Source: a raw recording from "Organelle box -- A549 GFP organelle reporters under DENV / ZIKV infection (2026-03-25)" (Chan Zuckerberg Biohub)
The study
Live A549 human lung adenocarcinoma cells, each well carrying one GFP-tagged organelle marker (NPM1, H2BC21, ACTB, SLC3A2 or G3BP1), were imaged in 3D every 6 h on a spinning-disk confocal. There were two uninfected wells, one Dengue-infected and one Zika-infected well per marker.

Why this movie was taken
It is one field of uninfected control well A2, part of a collection for comparing organelles and cell shape with and without virus. It was not chosen for what it shows and may be uneventful. Left: GFP-tagged H2BC21, marking chromatin, as a maximum projection that may not span the full cell depth. Right: one plane of label-free phase reconstructed from brightfield. Scale 0.353 µm per pixel. Only 4 frames, at 0, 6, 12 and 18 h after the first frame; filming began a few hours after virus was added to the infected wells. Cells can move, divide or detach unseen between frames. Fluorescence is reduced in size and shown with gamma 0.7 at fixed contrast; the brightest parts can saturate. Bleaching, drift and focus are uncorrected.

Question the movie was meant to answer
Without virus, what do the chromatin, shape, number and arrangement of the cells look like over 18 h, as a baseline for the infected wells?

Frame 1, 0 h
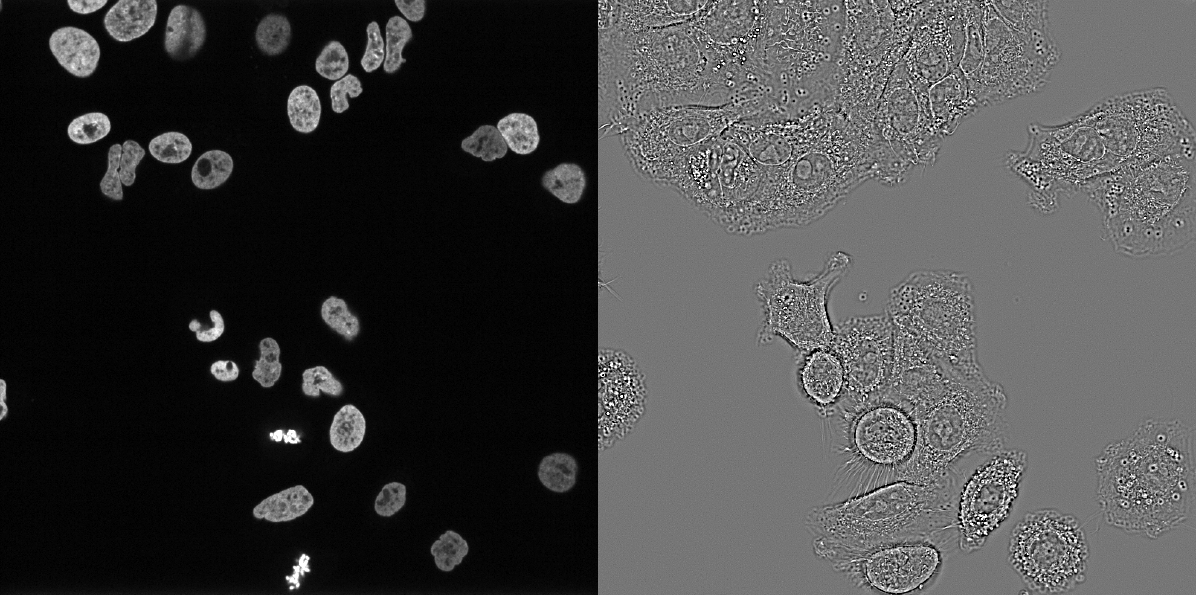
These are A549 cells, a lung adenocarcinoma line that grows as flat, adherent epithelial islands and spreads into free space by migrating and dividing. GFP-tagged H2BC21 is a core histone built into nucleosomes, so it reports where DNA lies and how tightly it is packed. Nucleoli, poor in H2B, appear as dark holes, while phase shows the cell bodies. Without virus, the well should show how much division, death and nuclear irregularity these cells produce on their own, the yardstick for Dengue and Zika.

The culture is subconfluent and proliferating. Cells form a large island, smaller groups and a few singles, covering about half the field. Most are in interphase, with finely textured chromatin around distinct nucleoli. Two cells are in mitosis: each has packed its chromosomes into one intensely bright, ragged bar 11 to 14 µm long and about 4 to 5 µm wide, which fits a chromosome plate seen near edge-on, in prometaphase or metaphase. One has rounded up fully, with retraction fibres still tethering it to the substrate; the other has drawn up into a dome.

Several nuclei are lobed or folded, and one is horseshoe-shaped with a small chromatin body beside it, possibly a micronucleus or a connected lobe. Such irregularity is common in cancer lines, and here it predates any comparison with virus. The horseshoe nucleus and a small, bright nucleus in a rounded neighbour could be recent daughters, but no division was seen. Differing H2B brightness probably reflects expression, compaction and depth.

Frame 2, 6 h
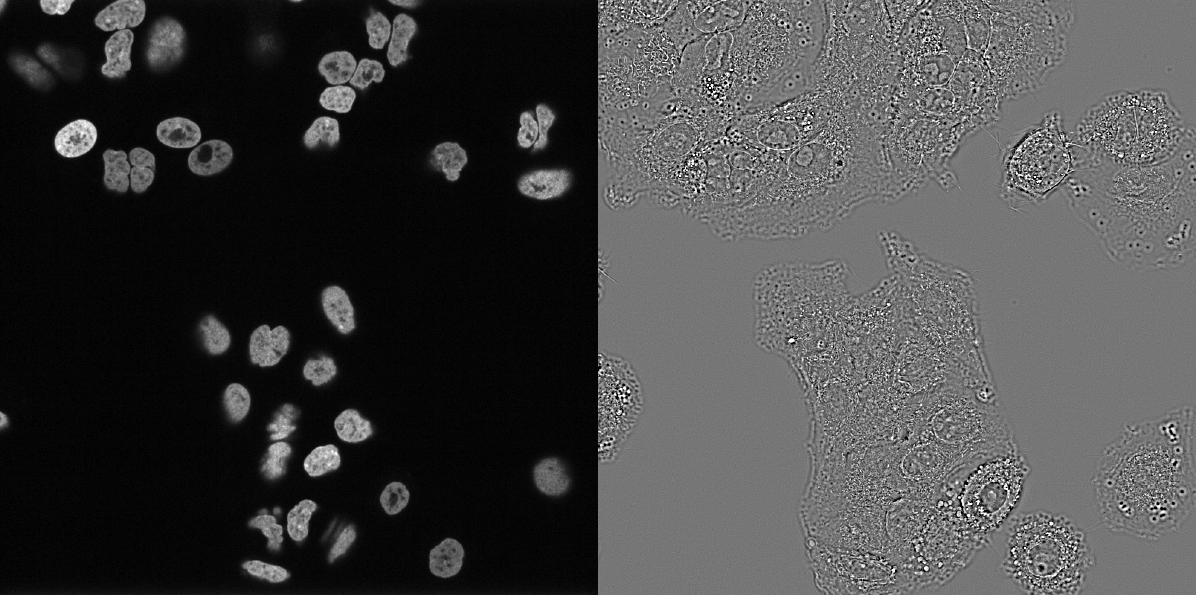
The two mitotic cells have left mitosis, and the lower cells have spread into one continuous sheet. No condensed figures remain. Where they lay, the sheet now holds extra interphase nuclei, about thirteen against nine, and most rounded cells have flattened. Both probably divided, and two close nuclei near the upper figure's site are likely daughters. Two divisions add only two nuclei, but two more are likely here: the large oval nucleus beside the upper figure has given way to two smaller, equally textured ones, and the elongated nucleus between the figures to another pair. Four divisions would account for the gain, although lineages cannot be traced across 6 h and cells could also have entered.

The horseshoe and small bright nuclei appear to have become larger, smoother and dimmer as their cells spread, which fits post-mitotic decondensation but does not prove they were sisters; both are also slightly blurred, so depth may contribute. One lobed nucleus lower in the island has small chromatin bodies beside it, possibly micronuclei from missegregation.

In the right-hand group, the dim nucleus's cell has contracted and moved aside. Its bright neighbour has given way to two closely apposed nuclei, but one ring of granular cytoplasm surrounds both, so this may be a division without cytokinesis or a deeply cleft nucleus rather than two daughter cells. The upper island stays cohesive; its faint, blurred nuclei probably lie partly outside the imaged depth rather than losing H2B. No cell is clearly dying.

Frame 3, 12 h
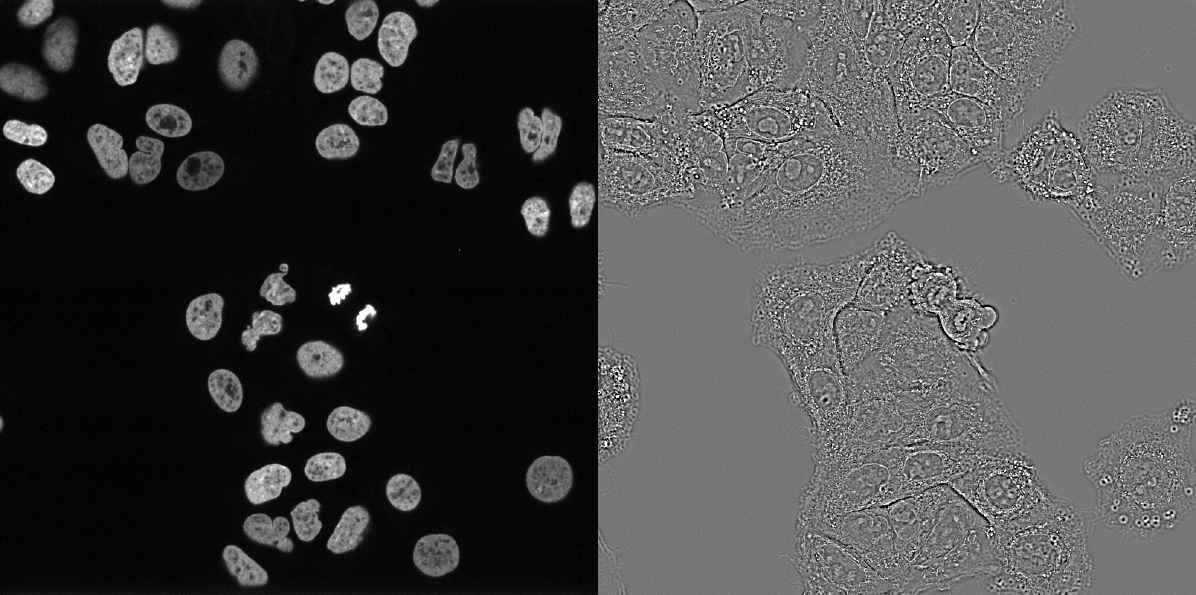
Proliferation continues, and one division is now caught in its final steps. At the upper edge of the lower sheet, a pair of fully compacted H2B masses, about 12 µm apart, lies in two rounded, blebbing cells still touching, which fits late anaphase or telophase with cytokinesis under way. The large oval nucleus there at 6 h was probably the mother.

Other divisions are inferred. The strongly labelled nucleus in the upper island has been replaced by two equally bright ones in adjacent cells, as expected if daughters share tagged histone. In the right-hand group, the lower nucleus has likewise given way to two well-separated ones, while the dim nucleus has become a pair inside one contracted cell, so its cytokinesis is not shown. Near the telophase, two misshapen nuclei replace a cleft one; one carries a small chromatin body on a thin stalk. It could be a nuclear bud or the remains of a chromatin bridge, and such buds can form after a bridged mitosis or during interphase (PMC2851613). The stalk points away from the other misshapen nucleus, which argues against a simple bridge between these two.

The closely apposed pair noted at 6 h remains in what looks like one cell, so it may be a binucleate cell or a deeply cleft nucleus rather than separate daughters. The thick, granular cells beside the lower sheet have flattened and joined it, and none is clearly dying.

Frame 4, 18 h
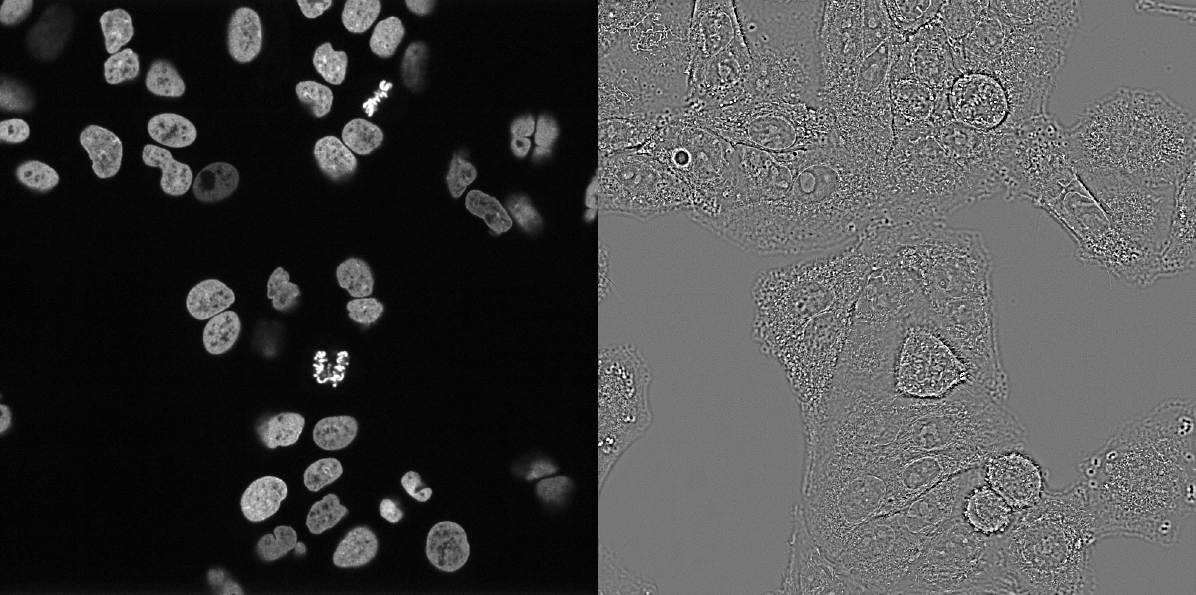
Three cells are now at successive stages of division, so proliferation continues as the islands join. In the upper island, a rounded cell holds an edge-on, slightly ragged chromosome plate, fitting metaphase or late prometaphase. In the lower sheet, a contracted cell carries separately resolved chromosomes in an open horseshoe about 14 µm across, probably prometaphase before alignment; the oval nucleus there at 12 h is the likely mother. Lower down, two touching round cells with small, compact nuclei have probably just divided, replacing a single nucleus; one of these nuclei curves around a deep cleft, much like the horseshoe nucleus at 0 h, which supports reading that one as a young daughter.

The telophase pair has become two textured interphase nuclei in flattened cells, showing that decondensation and respreading were completed within 6 h. One misshapen nucleus nearby stays irregular, but its stalked chromatin body is no longer visible; the other is now at most a faint blur, probably outside the imaged depth.

In the right-hand group, the closely apposed pair still appears to share one cell, favouring a binucleate cell. The dim pair, which shared a contracted cell at 12 h, now lies spread along an elongated strip with a thin line between the nuclei, so these are probably two cells. The lower sheet now meets the upper island, as does the right-hand group, and the large single cell at the lower right touches the lower sheet, probably through spreading and migration. Cells now cover about two thirds of the field, up from about half at the start. Blurred nuclei probably lie outside the imaged depth, and no cell is clearly dying.

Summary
The uninfected A549 cells cycle, divide and spread, progressively filling open substrate. H2BC21 reports this through chromatin: textured around dark nucleoli in interphase, intensely compact in mitosis. Cells round up to divide, then their daughters flatten back into the epithelium.

At 0 h, two cells held compact chromosome bars, probably plates seen near edge-on. By 6 h neither figure remained, extra interphase nuclei lay nearby, and the lower cells had formed one sheet; about four divisions there would explain the gain. At 12 h a late anaphase or telophase pair appeared at the sheet's edge in blebbing cells; by 18 h two interphase nuclei in flattened cells occupied that region, so respreading and decondensation took under 6 h if these are the same daughters. At 18 h one cell was near metaphase, another probably in prometaphase, and two round cells had probably just divided.

Nuclei rose from about 32 to 41, 45 and 50 at successive frames, counting partial and blurred ones, mostly through inferred divisions, although cells entering the field or imaged depth may contribute. Cell cover grew from about half to two thirds of the field. By 18 h spreading and migration had probably joined the lower sheet and the right-hand group to the upper island.

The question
The movie answers it partly. Without virus, interphase chromatin stays textured, with clear nucleoli wherever nuclei are in focus, and cells stay mostly flat and adherent; rounding accompanies division, though a few interphase cells are also thick or contracted. Mitotic figures are clear at 0, 12 and 18 h; none is seen at 6 h. Cell number rises throughout and separate islands merge by 18 h. Lobed nuclei and small chromatin bodies occur here too, and lobed or fragmented nuclei also appear in another uninfected well, so they cannot by themselves indicate infection. No cell clearly dies, but detachment between frames could be missed. One field, 6 h gaps and nuclei outside the imaged depth prevent reliable division rates, lineages or brightness comparisons, and infected wells are not shown.

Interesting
1. Possible binucleate cells. The closely apposed right-hand pair seems to share one cell from 6 to 18 h, one member looking subdivided at the end. The large cell at the lower right shows one nucleus at 12 h and two blurred ones at 18 h without an obvious boundary. This could mean failed cytokinesis, or deep clefts and unseen borders. Apposition alone is not enough: the dim nucleus's pair shared a contracted cell at 12 h but probably lay in two cells at 18 h. Confidence: moderate for the first, low for the second. Test: membrane dye, full-depth stacks and 5 min imaging.

2. Small chromatin bodies beside irregular nuclei, seen at 0, 6, 12 and 18 h. One lobed nucleus low in the lower sheet seems to keep such a body from 6 to 18 h, whereas the stalked one at 12 h is not seen later. They may be micronuclei formed by missegregation, or nuclear buds, which can also arise in interphase (PMC2851613). Confidence: moderate that they are present, low on origin. Test: lamin and centromere staining, plus tracking through mitosis.

3. A probably non-dividing cell. One upper-island nucleus with a single very large nucleolus persists through all frames while neighbours divide. Its H2B signal falls at every frame, to about half by 18 h, while its area barely changes and its outline stays sharp; an adjacent nucleus fades less by 12 h and then brightens, so bleaching or depth alone is an awkward explanation. The cell may be slow-cycling, arrested or simply between divisions, and may be losing reporter expression. Confidence: fairly high on persistence and fading, low on arrest. Test: FUCCI, EdU and NPM1 imaging over several days.

